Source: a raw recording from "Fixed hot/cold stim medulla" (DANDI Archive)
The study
Live larval zebrafish are imaged while the water flowing past them is warmed and cooled, to ask how neurons of the medulla represent hot and cold. Optical planes were recorded one after another, each during its own run of a roughly 18 min temperature sequence.

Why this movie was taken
It is one plane (index 11) of fish 90, 5 days post fertilisation, nac -/-; Elavl3-H2B:GCaMP6s, one of many such recordings, not chosen for its content. The indicator is in neuronal nuclei: each small spot is a nucleus, brighter when its neuron is active. One grey panel, aimed at the medulla; neighbouring regions may be included. 171 frames, each a 6.3 s average of 15 raw frames, 0-1068 s; 0.893 µm per pixel. Approximate temperatures (°C): 24.8 at start; cools to 18.5 (28-77 s); warms in steps, with partial coolings, to about 34 (77-223 s); near 32.5 (247-320 s); cools to 18.4 (320-412 s), held to 497 s; 25 (540-625 s); 32.5 (660-730 s); cools to 25.8 (803 s), then 18.4 (921 s), held to 970 s; warms to 29 (1005-1020 s); 25.3 (1050 s); 30 at end. Averaging and smoothing hide fast events; speckle is photon noise; motion and bleaching are uncorrected, the focal plane may drift, and the view may be rotated or mirrored.

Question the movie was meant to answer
Do any nuclei change brightness with water temperature, and if so which, where and when?

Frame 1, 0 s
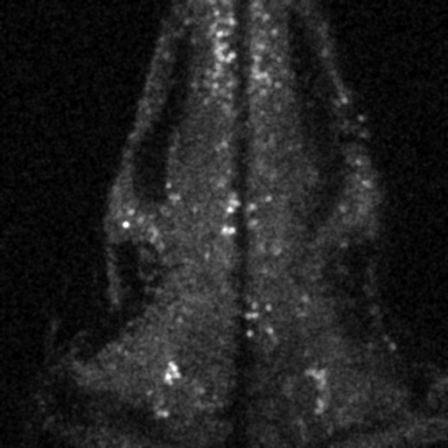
This is the hindbrain of a live 5-day-old zebrafish, aimed at the medulla, with two halves flanking a dark midline. The narrowing end probably leads toward the spinal cord and the broad end toward the rostral hindbrain, though the orientation is not given. Dark bands between the medial cell mass and the thin lateral strips are probably neuropil, where axons and dendrites meet and few nuclei carry the H2B-anchored GCaMP6s.

From other work, trigeminal and other somatosensory neurons carry skin temperature signals into the hindbrain, where circuits turn them into heat or cold signals and swimming commands. Firing admits calcium, which brightens the nuclear indicator slowly, over seconds. The experiment will cool and warm the water repeatedly, so a thermosensory neuron should follow the same phase each time, whereas spontaneous or motor-linked neurons need not.

Now, near 24.8 °C, most neurons sit at a dim, even baseline. Brighter nuclei form medial columns toward the narrow end, small groups beside the midline, and roughly paired clusters in the broad end; one lateral nucleus stands out alone. The pairing suggests matching cell groups on both sides. These neurons may be tonically active, or simply hold more indicator; a single frame cannot tell, nor show any temperature response.

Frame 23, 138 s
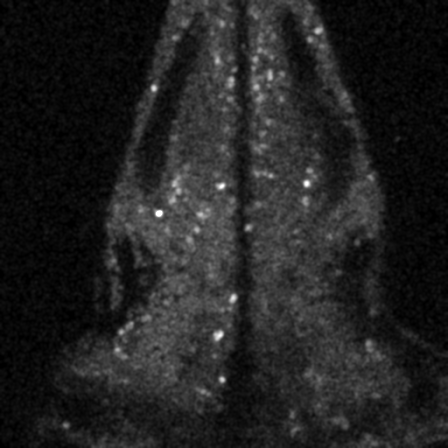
The active set of hindbrain neurons has turned over during the cooling to 18.5 °C and the start of rewarming, but only part of it fits temperature. The best cold candidates are a few nuclei along the lateral edge of one broad-end half, and a nucleus just beside the midline. All brighten towards the coldest point, stay bright early in warming, then dim by 138 s. A pair of nuclei at the neuropil edge joins briefly, brightest around 82–100 s as warming starts. The opposite half's broad-end cluster held through cooling and faded once warming began, whereas its apparent partner had already weakened before cooling, so the pair does not act as one unit.

As the water warms, a different lateral nucleus, two near the midline and small groups on both sides are bright. Several had also lit during cooling, so warmth alone cannot explain them; spontaneous or swim-related firing is equally plausible. The medial columns, bright in the cold, are now dimmer. The lateral tissue outline changes clearly from about 100 s, so the optical section has moved and some nuclei have been swapped rather than silenced. A second cooling is needed to test these candidates.

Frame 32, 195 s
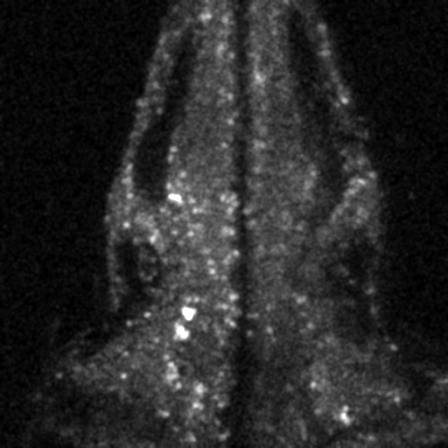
Activity in the hindbrain shifts from one half to the other during warming, which heat alone does not readily explain. Around 151 s a small lateral cluster, with a nucleus nearer the midline, lights up in the half that was quiet before. By 163 s, two compact clusters at the mirrored position in the opposite half become the brightest in the plane as the first group fades. They stay bright to 195 s, joined by many nuclei along that side of the midline and a group at the neuropil edge. The first group flares again near 176 s without silencing them.

In other work, mutually inhibiting hindbrain populations alternate between sides and bias turning (PMC4841782). A similar circuit, perhaps influenced by warmth, may be acting here, but one switch cannot establish it. A cluster in the far broad end, in the half that fell quiet, instead stays bright from 151 s to 188 s and weakens slightly by 195 s.

The isolated lateral nucleus bright at 138 s has faded, so it does not simply follow warming. The optical section also moves strongly between about 138 and 170 s, so part of the change of cast reflects different nuclei entering the plane.

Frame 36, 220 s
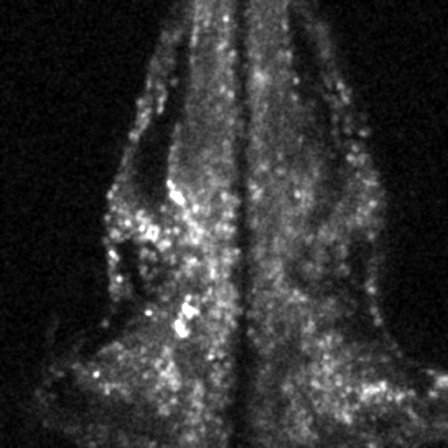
As the water nears its warmest, about 34 °C, the hindbrain switches abruptly from sparse, localised activity to broad recruitment. Between 214 and 220 s, many nuclei brighten along the neuropil edge and medial mass of the already active half, and across the broad end on both sides. Strong heat may be driving widespread sensory and arousal activity or a vigorous swim attempt. In other work, heating provokes swimming in larvae, but no behaviour is recorded here. Neuropil borders and lateral nuclei also change, so movement or a focal shift probably contributes; whether the brightening lasts will help separate these.

Before this, the two sides briefly trade activity again. At 201 s, a cluster and nuclei beside the midline light up in the quieter half while the opposite paired clusters dim; by 207 s, this reverses. That modestly supports mutual inhibition between sides. The far broad-end cluster's weakening at 195 s was only temporary: it remains bright through 214 s, then stands out less.

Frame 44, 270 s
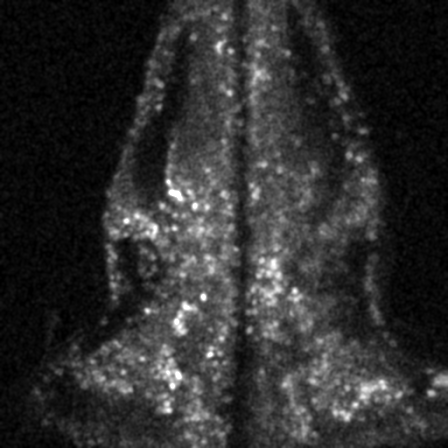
The side-to-side alternation persists in the hindbrain while the water stays hot, settling near 32.5 °C, so heat level alone does not set which side is active. At 245 s, medial nuclei in the quieter half brighten as those along the opposite side of the midline dim. This reverses partly by 264 s. At 270 s the same medial group lights up more strongly, while the two compact clusters opposite weaken without going silent. Recurrence strengthens the case for mutually inhibiting populations, as in known turning circuits. However, the tissue at the narrow end also shifts at 245 and 270 s, so tail or body movement may accompany the switches, and a focal shift may exaggerate them.

The broad recruitment at 220 s outlasts that moment, so a brief movement is not its whole cause. The far broad-end cluster recovers from 226 s and stays bright to 270 s, dipping at 245 and 270 s, which makes it another warm candidate. Nuclei at the neuropil edge and in both broad-end halves also stay fairly bright, pending the next cooling.

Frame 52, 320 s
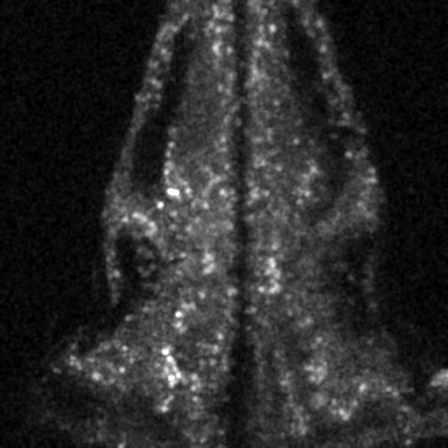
The hindbrain keeps switching sides during the steady hot period near 32.5 °C, now with a rough rhythm. The medial group that lit at 270 s fades by 289 s, while the compact clusters opposite brighten, joined by nuclei beside the midline at the mirrored position. The sides swap at 295 s, swap back by 302 s, and the medial group strengthens again by 320 s. With 245 s, its main peaks come about 25 s apart at nearly constant temperature, suggesting an internally generated oscillator. In other work, a self-oscillating hindbrain circuit tied to gaze and turning has a period near 20 s (PMC5608914), and warmth speeds its switching (PMC10171858). That circuit lies mainly in the rostral hindbrain, so these medullary neurons may follow it, or track eye position, rather than generate the rhythm. Exclusion is incomplete: some medial nuclei on both sides are bright at 320 s.

The broad recruitment wanes before cooling begins, most clearly in the broad end by 302–320 s. Those nuclei may be adapting to sustained heat or reflecting fading arousal; bleaching or focal drift could contribute. The far broad-end cluster declines with them from about 308 s. They are thus weaker candidates for sustained warmth signals, whereas the brightest neuropil-edge nuclei persist.

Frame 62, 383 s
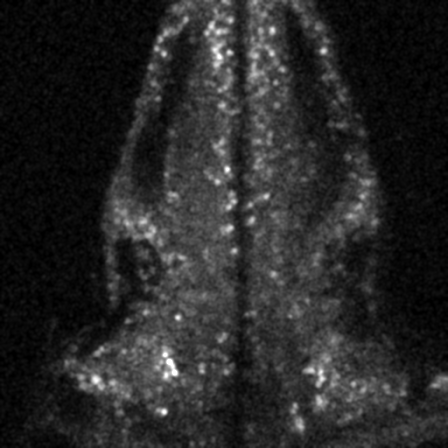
Cooling from about 32.5 to 23 °C replaces the hindbrain's warm-period pattern with one resembling the first cold phase, giving the best evidence yet for temperature-linked firing. The bright neuropil-edge nuclei, and a group at the same level in the opposite half, stay active through early cooling. The opposite group weakens by 352 s, and both have dimmed strongly by 364 s, near 26 °C. These are now bilateral warm candidates, perhaps with a threshold in the mid-20s. The far broad-end cluster fades earlier, below half its peak by about 351 s, so it too behaves like a warm cell group.

From 352–364 s, the medial columns toward the narrow end brighten again, as do lateral-edge nuclei in the same broad-end half as the earlier cold candidates. The paired broad-end clusters nearer the midline also strengthen, and small nuclei light up along both sides of the midline. Because some tissue dims while other tissue brightens, bleaching cannot explain this, and the optical section changes little between 352 and 383 s.

The medial group fades by 333 s as its counterpart brightens; by 364 s both are weak apart from one nucleus, so cooling may slow or silence the alternation.

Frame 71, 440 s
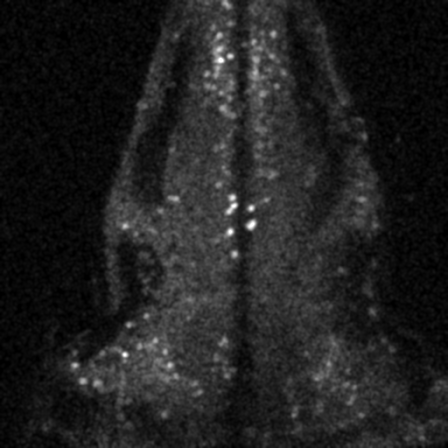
Once the water reaches about 18.4 °C and stays there, the hindbrain's cooling response separates into a transient and a sustained part. The compact cluster within the broad-end half holding the earlier cold candidates fires strongly to 402 s, then falls by 415 s as cooling ends; its counterpart also fades. They may signal falling temperature rather than cold itself, or adapt quickly. A few nuclei near that half's lateral edge peak later, around 415–421 s, then weaken.

A small set of nuclei flanking the midline does the reverse: they brighten steadily from 390 s and dominate the plane at 440 s. They are the best candidates yet for a sustained cold signal. Both sides are active together, unlike the alternating warm-period groups.

A pair of nuclei at the neuropil edge, apparently the pair that was bright in the heat, lights again at 421–433 s and fades by 445 s. It did the same just after the first cold minimum, so these neurons may answer both extremes, unless a near neighbour has entered the plane.

Elsewhere activity wanes, including the lateral strips, though the medial columns partly persist. Cold may suppress general firing, but the section also drifts from about 420 s, which probably contributes in the strips.

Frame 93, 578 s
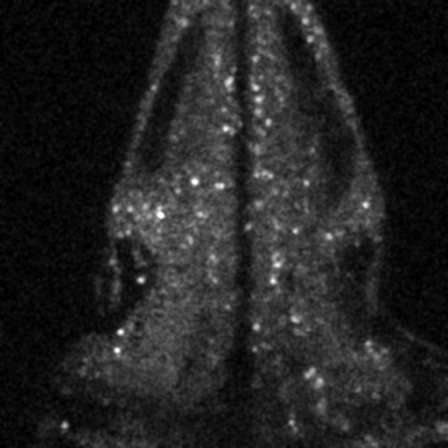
The hindbrain falls quiet during the cold hold, then revives as the water warms. I would narrow the sustained-cold idea from 440 s: most nuclei flanking the midline fade by 465 s, but one bright spot, perhaps two adjacent nuclei, persists to 509 s, dims with warming and is faint by 553 s. The others probably adapt or fire transiently. The medial columns also stay active until 509 s and weaken by 534 s, supporting their link to cold. A lateral-edge nucleus in one broad-end half, bright at 465–484 s, fades by 534 s.

By 534 s, near 25 °C, a row of nuclei in the lateral tissue beside the neuropil and one nearer the midline light up. The lateral strips change shape over 534–553 s, and the optical section moves farther than at any earlier time, so much of this new cast has probably come into the plane rather than woken. Recruitment then spreads to many nuclei on both sides from 553 to 578 s while the section holds still and temperature is steady. That spread is more likely real firing, perhaps slowly building arousal after the cold.

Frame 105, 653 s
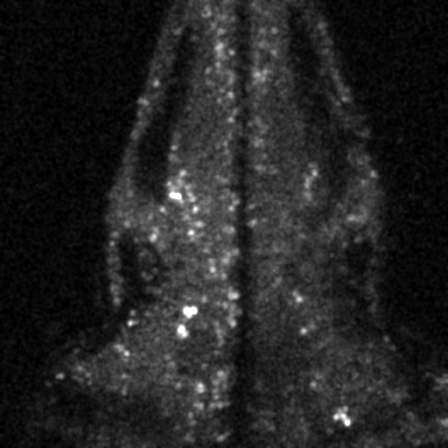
Renewed warming re-engages the hindbrain's warm-period pattern, making a thermosensory contribution more convincing. At steady 25 °C, the brightening across many nuclei at 578 s eases by 603 s; the optical section starts to return from about 590 s, so this may be arousal passing or those nuclei leaving the plane. As the water warms from 625 s, the neuropil-edge group in one half brightens by 641 s (about 28 °C) and is among the brightest by 647–653 s. Its partner opposite was already active at 25 °C from about 591 s and does not strengthen in step. Two warming episodes and dimming on cooling make the first group the best warm candidate.

At 647 s, two compact clusters in that half light up, and by 653 s nuclei along its side of the midline have joined, while the opposite midline nuclei stay dim. This resembles the set seen alternating earlier; warmth may restart that circuit, but no switch has occurred yet. The far broad-end cluster opposite climbs gradually from about 600 s and is bright by 653 s.

The medial columns were bright again at 25 °C from 591 s, so they are not cold-specific as I suggested. The section moves quickly at 640–653 s, so some of this recruitment is also nuclei entering the plane.

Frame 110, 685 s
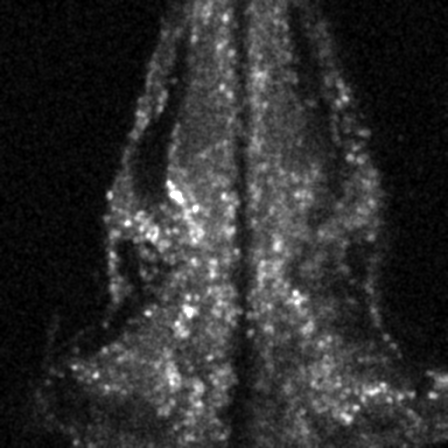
The hindbrain repeats its earlier hot-water sequence: activity first favours one half, then abruptly spreads to both. The two compact clusters stay bright from 653 to 678 s, longer than a half-cycle of the earlier 25 s rhythm, so a temperature near 32.5 °C does not by itself fix the switching period. Their mirrored counterparts flare at 666 s without silencing them, and two medial nuclei opposite light up at 672–678 s, so exclusion between the sides is loose.

At 685 s the compact clusters dim while many nuclei brighten in the opposite medial mass and across both broad-end halves. The far broad-end cluster, steady until then, stands out less, as at 220 s. Because this burst comes about 25 s into steady heat, accumulated heat drive, arousal or a swim attempt is likelier than a direct temperature readout. The lateral strips change too, so movement or focal shift may contribute.

The neuropil-edge group in the more active half stays bright throughout, strengthening it as a warm candidate; its partner is weaker and less steady.

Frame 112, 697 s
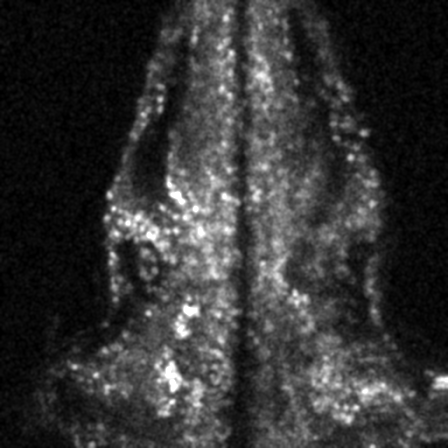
Hindbrain activity swings back toward the half with the two compact clusters while the water holds near 32.5 °C, so this shift also probably arises within the brain rather than from a temperature step. The compact clusters recover by 691 s and stay bright at 697 s, so their dip at 685 s was brief. The matching group across the midline dims at 691 s and only partly recovers, consistent with loose competition between the sides.

In the favoured half, recruitment spreads. Nuclei in the tissue between the lateral edge and medial mass brighten at 691 s, and many more join by 697 s; a broad-end cluster then flares. Sustained heat drive, or arousal building on it, could recruit these neurons late. The neuropil-edge group stays active but eases slightly, so it does not simply scale with this wave.

The medial columns dim at 691 s, then brighten on both sides, further evidence against cold specificity. The lateral strips also change at 691 s and partly return, so a brief focal shift may exaggerate that dip.

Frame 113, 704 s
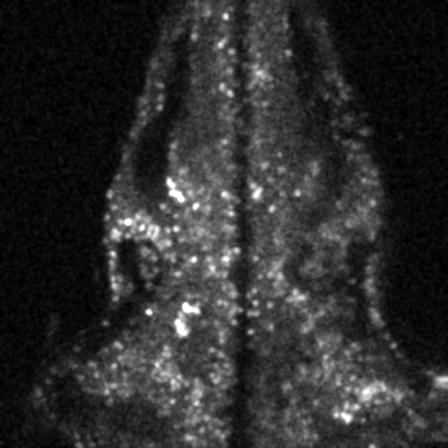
The hindbrain's broad wave collapses within about 6 s while the water holds near 32.5 °C, leaving a smaller set of persistently active neurons. The broad-end cluster that flared at 697 s fades sharply, and the tissue between lateral edge and medial mass, the medial columns and the lateral strips all dim. That wave was therefore probably a passing burst of arousal or swim drive, not a readout of temperature. The lateral strips keep the same outline and nuclei across the collapse, so a lasting focal shift is not needed to explain it. Nuclei look crisper at 704 s, so brief movement during the burst may have blurred and spread the earlier signal.

The two compact clusters stay very bright while their mirrored group weakens, so the bias toward their side continues. It is still loose: several small nuclei across the midline brighten, both level with the clusters and level with the neuropil-edge group.

The neuropil-edge group remains bright as its surroundings fade, which strengthens it as a sustained warm candidate. The far broad-end cluster also persists.

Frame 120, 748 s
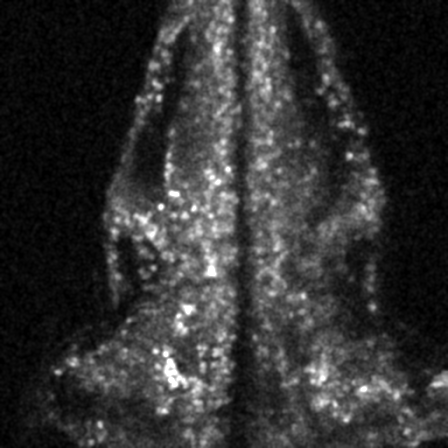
The hindbrain stays biased toward the half with the two compact clusters through the rest of the steady hot period, then changes as cooling begins. These clusters remain bright from 704 to 741 s while the mirrored group stays mostly weak, and the small nuclei lit across the midline at 704 s fade by 710 s. No full swap appears, so the earlier 25 s rhythm is not a fixed response to 32.5 °C; sustained drive may be holding one side active.

The broad-end cluster in that half fires again at 710–716 s, eases by 735 s and brightens strongly at 748 s, so it was not tied only to the passing wave at 697 s.

At 748 s, near 31 °C, the compact clusters and the brightest neuropil-edge nuclei dim while the medial columns and lateral strips brighten on both sides. Falling heat drive could contribute, but outlines also change, and a similar dip in the compact clusters at 729 s reversed, so a focal shift is plausible. Further cooling must show whether the dimming lasts.

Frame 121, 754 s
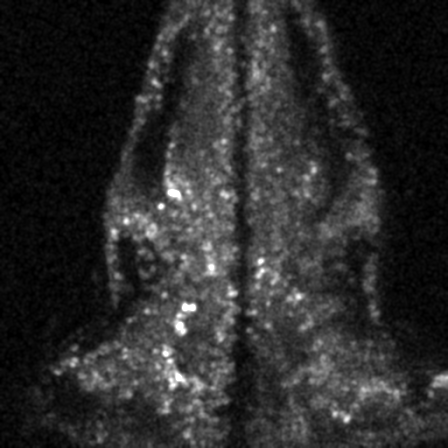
The hindbrain returns within one frame to its warm-period pattern, although the water has kept cooling to about 30 °C. The dimming at 748 s was therefore not the start of a cooling response. The two compact clusters brighten again, and the neuropil-edge nuclei in the same half flare to among the brightest in the plane. A few nuclei at the matching level opposite light up too, so both sides of this warm-candidate group are active. That fits a threshold in the mid-20s, which the water has not yet reached.

The medial columns and lateral strips lose their brightening together, as does much of the opposite broad end. The strips show the same outline and nuclei at 748 and 754 s, so the section has not jumped back as the brightness falls. A passing burst of arousal or swim drive, as at 697–704 s, explains this better than a focal shift, and its one-frame duration argues against recruitment by cooling.

A few nuclei just across the midline, level with the compact clusters or slightly toward the narrow end, also brighten, so exclusion between sides remains loose. The broad-end cluster in the favoured half eases but stays active.

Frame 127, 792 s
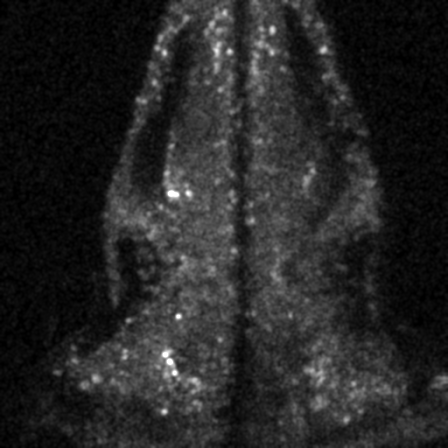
Cooling from about 30 to 27 °C now thins out the hindbrain's warm-period activity, and the midline-flanking groups drop out before the neuropil-edge group. The two compact clusters fade by 766 s, recover partly at 773–779 s, then sink again. By 792 s essentially one nucleus between them remains bright. Nuclei across the midline persist a little longer, to 760 s, but are lost by 766 s and do not return as the clusters dim. With both sides weakening, falling heat drive probably outweighs competition between them, as in the first cooling.

The neuropil-edge group stays bright in the favoured half, and its weaker partner also persists, consistent with the proposed mid-20s threshold. A few broad-end nuclei in the favoured half remain active too. The far broad-end cluster opposite falters from 779 s and is weak by 792 s, losing its firing during cooling for the second time.

The medial columns brighten on both sides by 785–792 s. Cooling may favour them, as before, but their activity at 25–32 °C and a possible focal shift argue for caution.

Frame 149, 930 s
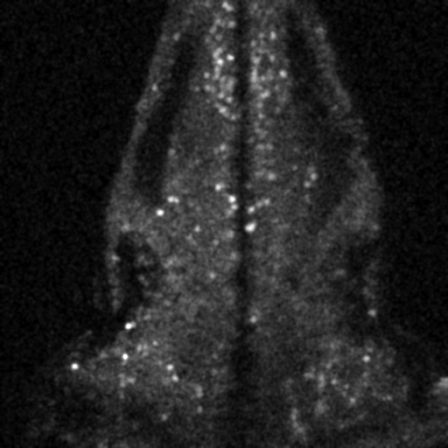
The hindbrain's final cooling replaces its warm-period pattern with a sparse cold-phase set, repeating the first two coolings. At 798 s, near 26 °C, the neuropil-edge group dims abruptly and its partner weakens, while the medial columns, lateral strips and paired broad-end clusters flare together for one or two frames. The same exchange came at 364 s at almost the same temperature, which supports a mid-20s threshold. However, a few nuclei at both sites relight in the deep cold by 930 s, as happened after the two earlier coolings. If they are the same neurons, allowing for a small tissue shift, that group is not purely warm-tuned.

Nuclei flanking the midline appear on both sides by 817 s. One becomes dominant from 886 s, and several opposite brighten by 930 s, at about 18.4 °C. Lateral-edge broad-end nuclei in the favoured half also sharpen from 886 s. These recurrences strengthen both as cold candidates, while the medial columns stay active throughout.

The broad-end cluster in the favoured half burns to 836 s and fades by 886 s, across a near-steady stretch and the start of deeper cooling. If this is the cluster I suggested signals falling temperature, that idea weakens. Its counterpart opposite flares at 798 s and also fades by 886 s, while the far broad-end cluster goes dark by 836 s. The lateral strips dim too, perhaps partly from focal drift.

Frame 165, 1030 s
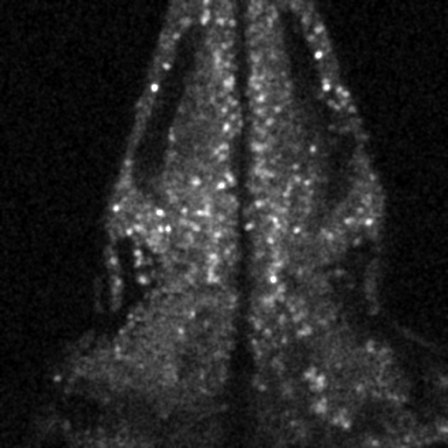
The hindbrain's sustained-cold set switches off on rewarming, and broad recruitment follows later. Nuclei flanking the midline stay bright through the 18.4 °C hold; the dominant one is still bright at 980 s, as warming begins, but weak by 999 s, near 27 °C. A second hold-and-release strengthens these as cold candidates. The lateral-edge broad-end nuclei fade sooner, mostly by 980 s.

As warming continues, the neuropil-edge group in the favoured half returns, weakly at 1005 s and clearly by 1018 s, with a few nuclei opposite. The brightest spot nearby, at 1005–1018 s, is the isolated lateral nucleus seen in the first warming. It also fired in the cold, so it does not follow heat and should be kept apart from the edge group.

By 1030 s, after the 29 °C peak, many nuclei brighten in the medial mass, medial columns and lateral strips on both sides, plus the far broad-end cluster; the favoured half's broad end stays dim. The tissue outline again resembles 578 s, so rewarming from cold brings the same shifted section into view. Within it, the brightening after 1018 s probably adds arousal or swim drive after warming, rather than a direct temperature readout.

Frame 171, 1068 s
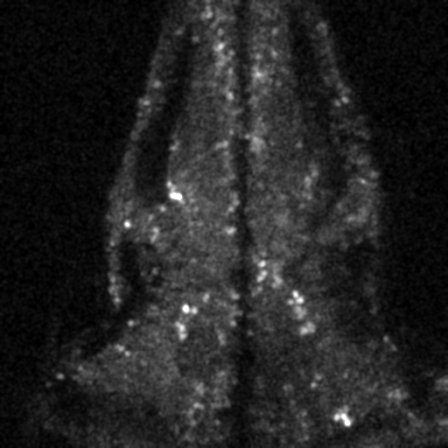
The hindbrain ends by re-engaging its warm-period set as the water climbs from about 25 to 30 °C. The neuropil-edge group in the favoured half, faint at 1055 s, lights up at 1062 s and is the brightest at that level by 1068 s, while its partner glows only weakly. Another return on warming makes this the best warm candidate, though one-sided and not purely warm-tuned.

The mirrored clusters opposite brighten first, by 1049 s near 25 °C, and stay on; the two compact clusters join strongly at 1068 s. Both sides are therefore active together, so strict mutual exclusion does not hold. The far broad-end cluster lights strongly from 1049 s and stays on, its third return with warming, while the separate paired cluster nearer the midline fades.

The broad recruitment persists to 1043 s, then changes within a frame as the lateral tissue and many crisp nuclei switch together, though overall brightness barely falls. The section has moved back toward its warm position, so this is mainly an exchange of nuclei. A focal shift therefore explains the abrupt end of the 1030 s recruitment, and it also helps bring the warm-period set back into view.

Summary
Skin temperature signals reach the hindbrain through sensory neurons in other work; here, nuclear GCaMP6s reports only the slow firing of hindbrain neurons. At 0 s a few groups were active. During warming, neuropil-edge neurons became active, more strongly in one half, together with compact clusters nearer the broad end and a far broad-end cluster opposite. Around 245–320 s, medial groups in opposite halves traded activity at nearly constant heat, probably through internally generated competition.

Cooling removed this set by about 364 s. Nuclei flanking the midline then brightened, with one spot persisting in the cold to 509 s. Rewarming restored the warm-period set by 653 s. The final cooling switched much of it off at 798 s, near 26 °C as before, midline nuclei lit again to about 980 s, and warming brought back the edge, compact, mirrored and far clusters by 1068 s. Broad waves at 220 and 685 s came late in strong heating and may be heat-evoked arousal or swim drive. Those at 578 and 1030 s coincide with a shifted optical section.

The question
Yes, a minority of nuclei do. One nucleus beside the midline follows temperature inversely through the whole movie (correlation about −0.9), bright in all three cold phases: 60–85, 400–509 and 886–980 s. Others flanking it and along one broad-end lateral edge share this less completely. The warm set is the neuropil-edge group, the compact clusters and the far broad-end cluster (about +0.8 for the strongest): bright at roughly 160–330, 653–770 and by 1068 s, and mostly dim in the cold. The edge pair also fires briefly around 82–100, 421–433 and 916–967 s, so it may answer both extremes. Some nuclei of the medial columns lean towards cold; many others there do not.

The main confound is that the optical section itself follows water temperature, lagging by about a minute. Allowing for this, about 34 of 579 spots remain linked to warmth and 10 to cold, against almost none when the temperature record is shifted in time. In a neighbouring plane of this fish, recorded separately, nuclei at the matching midline and edge sites show the same signs. The movie cannot separate temperature from arousal or swimming.

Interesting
1. Medial groups traded sides, in antiphase and with peaks about 25 s apart at 245–320 s, yet the rhythm was absent at 650–770 s in similar heat and both sides were active at 1068 s. In other work a gaze- and turning-related hindbrain circuit cycles near 20 s (PMC5608914); these neurons may follow it. Confidence is moderate to low, with only about four cycles. Record eye and tail movements at constant temperature and silence one side.

2. The strongest warm candidates sit at the neuropil edge and look lopsided. Their partners fade in this plane during the hottest periods, yet follow warmth well in the neighbouring plane. The asymmetry is therefore probably an unevenly cut, moving section rather than unequal drive. They may receive thermosensory input at the neuropil. Image whole volumes during randomised steps and trace inputs.

3. The tissue section moves along a continuum with temperature, not between two fixed states: towards one neighbouring plane in heat, and towards the other in the minute after cold. Thermal expansion of the mount, or a change in posture, could do this and mimic thermosensory recruitment. I am fairly confident of the shift, unsure of its cause. Add a calcium-independent nuclear label, paralyse the fish and correct axial position frame by frame.

